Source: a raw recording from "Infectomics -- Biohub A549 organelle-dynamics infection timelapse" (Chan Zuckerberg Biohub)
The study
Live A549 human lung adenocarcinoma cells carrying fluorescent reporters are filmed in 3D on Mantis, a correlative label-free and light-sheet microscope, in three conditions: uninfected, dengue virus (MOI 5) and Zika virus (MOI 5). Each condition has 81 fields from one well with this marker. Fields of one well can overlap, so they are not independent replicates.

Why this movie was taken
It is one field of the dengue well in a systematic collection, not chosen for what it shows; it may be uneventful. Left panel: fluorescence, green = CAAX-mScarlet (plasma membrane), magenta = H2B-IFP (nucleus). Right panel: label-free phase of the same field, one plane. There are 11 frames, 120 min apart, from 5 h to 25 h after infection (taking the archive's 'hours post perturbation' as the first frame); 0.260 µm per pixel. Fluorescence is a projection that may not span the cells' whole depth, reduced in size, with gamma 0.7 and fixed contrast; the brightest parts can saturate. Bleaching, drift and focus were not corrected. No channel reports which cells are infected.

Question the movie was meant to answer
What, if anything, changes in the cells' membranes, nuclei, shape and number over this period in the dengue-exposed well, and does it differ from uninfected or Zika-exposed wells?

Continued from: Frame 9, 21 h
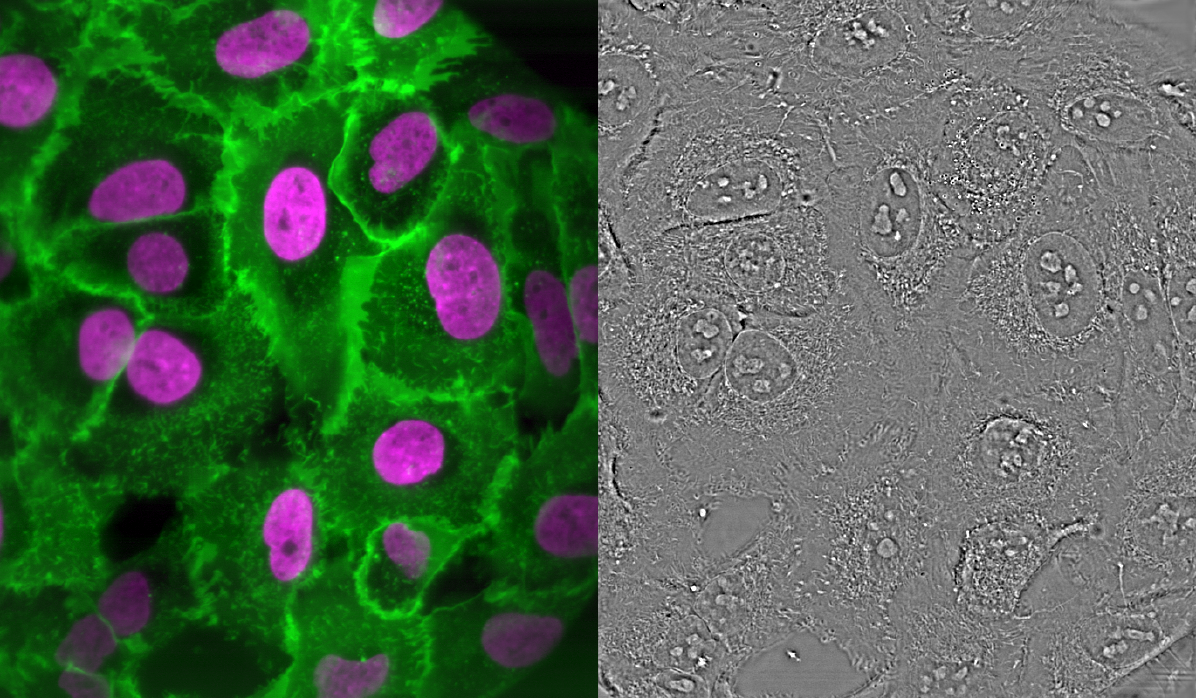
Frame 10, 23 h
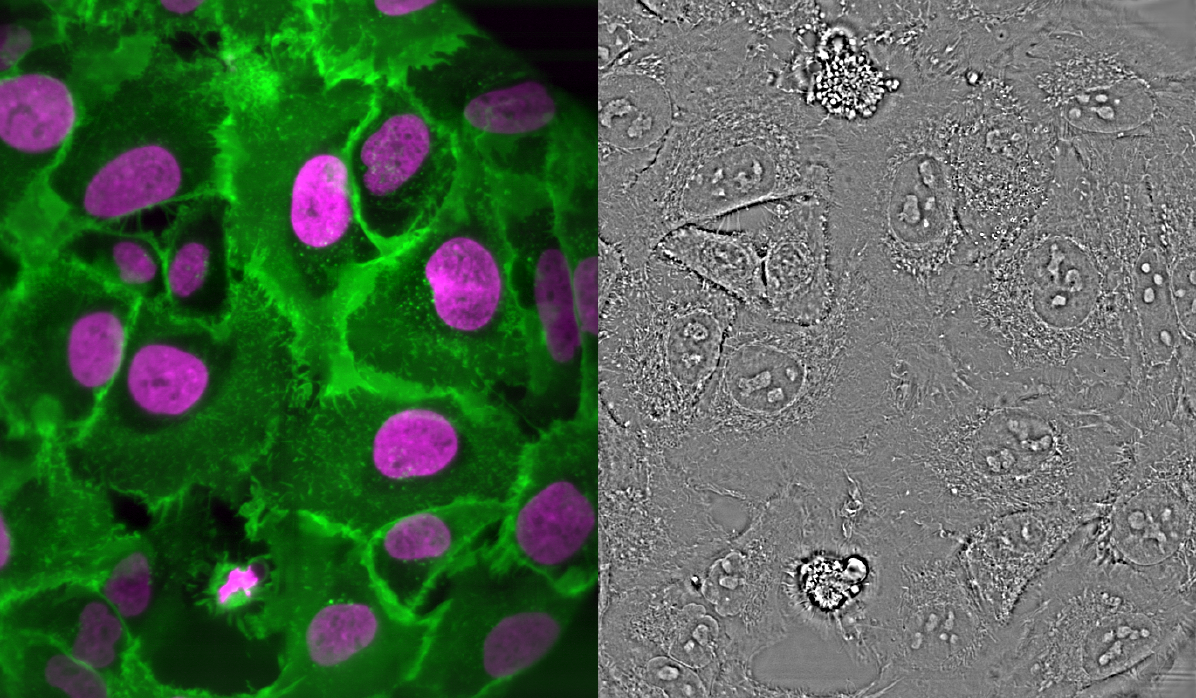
Cell death has appeared for the first time. The bright lower cell with the waisted nucleus has very probably collapsed: its flat body and large nucleus are gone, and nearby lies a shrunken, blebbed, granular remnant with compact, intensely H2B-bright chromatin and short retraction fibres. Pyknosis with blebbing fits apoptosis better than mitosis. At the top, the cell whose nucleus was sharply notched at 17 h has also gone: phase shows a similar blebbed clump under a CAAX haze, and only faint H2B specks remain, so its chromatin probably broke down or lifted out of the projection. Both cells looked spread at 21 h, so collapse took under two hours. Dengue need not be the cause: in A549 cells almost all infected at this same dose, another study saw no obvious change in morphology at 28 h (PMC3966871), and uninfected fields of this experiment also contain blebbed remnants. Light stress or background death remain possible.

The small cell on the left has almost certainly divided. Its single round nucleus is replaced by two smaller ones that together carry about the parent's H2B, separated by a new membrane border, while retraction fibres span a gap above. Proliferation and death therefore coexist.

The gap cell has spread again into a wedge with a smooth oval nucleus, so its contractions still reverse.

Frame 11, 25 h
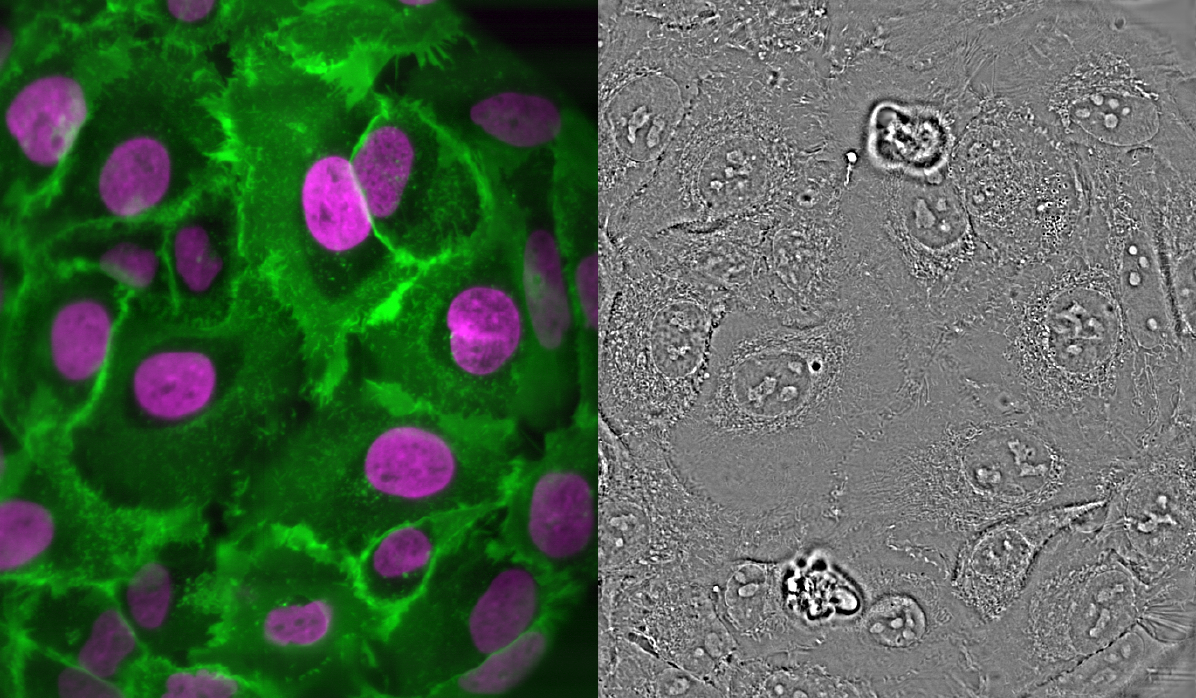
The surviving sheet is closing over its losses. Around the dead lower cell, neighbours have spread across most of the bare substrate, and one nucleus has moved toward the vacated space, probably by crawling into a newly freed edge. The blebbed remnant persists in phase, but its condensed H2B signal is gone, so its chromatin has probably lifted out of the projection or been degraded. The upper remnant has shifted across the sheet, so it is only loosely held. No new death is visible.

The two small left cells keep their shared border while flattening, and the fibre-spanned gap above them has closed. This supports the inferred division and shows its products re-spreading normally.

The broad CAAX band beside the central cell has broken into short patches, probably as overlapping lamellae slid apart. The right-hand nucleus keeps its side notch, and the band of denser H2B crossing it from there, already forming at 23 h, has sharpened; this is most likely a fold that stacks chromatin, with nucleoli intact. Across the movie, motility and division persist with late, sparse death; uninfected fields hold similar blebbed remnants, so that death cannot be assigned to dengue.

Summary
These A549 cells behaved as a loose, motile epithelium, balancing crawling and adhesion against actomyosin contraction, inferred here from shape. From 5 to 9 h, neighbours opened and closed gaps, leaving retraction fibres where they withdrew. A dim upper-right cell rounded at 9 h and was followed at 11 h by a close pair of nuclei, a probable division. Another cell entered prometaphase at 11 h; two dim interphase nuclei at 13 h, each with about half the parent's H2B, very probably belong to its daughters. The small gap cell contracted and ruffled at 5, 15 and 21 h, squeezing its nucleus, but re-spread between and afterwards with the nucleus smooth. Nuclear deformation came and went throughout: two nuclei were lobed at 5 h and smoother by 7 h, one of them notched again from 11 h, and another was sharply notched only at 17 h. By 23 h, a small left cell had almost certainly divided. Two spread cells had been lost, leaving blebbed remnants; one, very probably the bright lower cell, showed pyknotic chromatin. By 25 h, survivors covered most of the bare substrate. Known dengue replication fits within this period, but neither reporter follows it, so no cell's fate can be linked to infection.

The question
Partly answered. Membranes and shapes changed continually but mostly reversibly, and the sheet became more continuous. Nuclei with clearly irregular outlines were about 4 of 15 scored at 5 h and 3 of 16 at 25 h, so they did not accumulate. Roughly 19 nuclei were visible at 5 h and 25 at 25 h, counting those cut by the edge; division, migration and field drift all could contribute. Mitosis was caught at 11 h, with other divisions inferred by 11 and 23 h; the two deaths appeared at 23 h. Three uninfected fields show the same crawling, ruffling, gap closure and lobed nuclei, along with mitosis and blebbed remnants, so nothing here is distinctive of dengue. H2B signal falls in all three wells, so dimming is not a viral effect either. One Zika field differs: bean- and horseshoe-shaped or split nuclei become common from about 13 h (irregular outlines about 6 of 13 at 5 h, 13 of 19 at 25 h by a rough score). With one well per condition, few fields compared and no infection label, these are descriptions, not tested differences. In A549 cells infected with dengue at this dose, another group saw no obvious morphological change at 28 h (PMC3966871), and extracellular virus peaked only near 36 h in a further study (PMC7200986), so this window may end before overt damage.

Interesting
1. The gap cell repeatedly contracts and recovers, with its nucleus deforming and rounding in step. This suggests recurrent cortical contractility rather than injury. I am fairly confident of the reversals, less of any rhythm. Five-minute imaging with a myosin reporter and ROCK inhibition would test it.

2. Both lost cells had had indented nuclei: the bright lower one from the first frame, the top one in a transient 17 h notch. Indentation was also common in survivors, so it is a poor predictor. The lower cell's nucleoli looked fewer and rounder by 21 h, which could be nucleolar stress before apoptosis, but similar round nucleoli occur in surviving cells; confidence is low. Fibrillarin or nucleolin imaging with a caspase reporter and later viral-antigen staining would test it.

3. The upper-right cell, whose nucleus was lobed at 5 h and notched from 11 h, has coarse, dark-dotted cytoplasm at 25 h. Lipid droplets, vacuoles or infection-related membrane remodelling are possible; the texture is moderately clear, its cause unknown. Lipid, lysosome and ER markers plus NS3 or dsRNA staining, in infected and uninfected wells, would separate these.

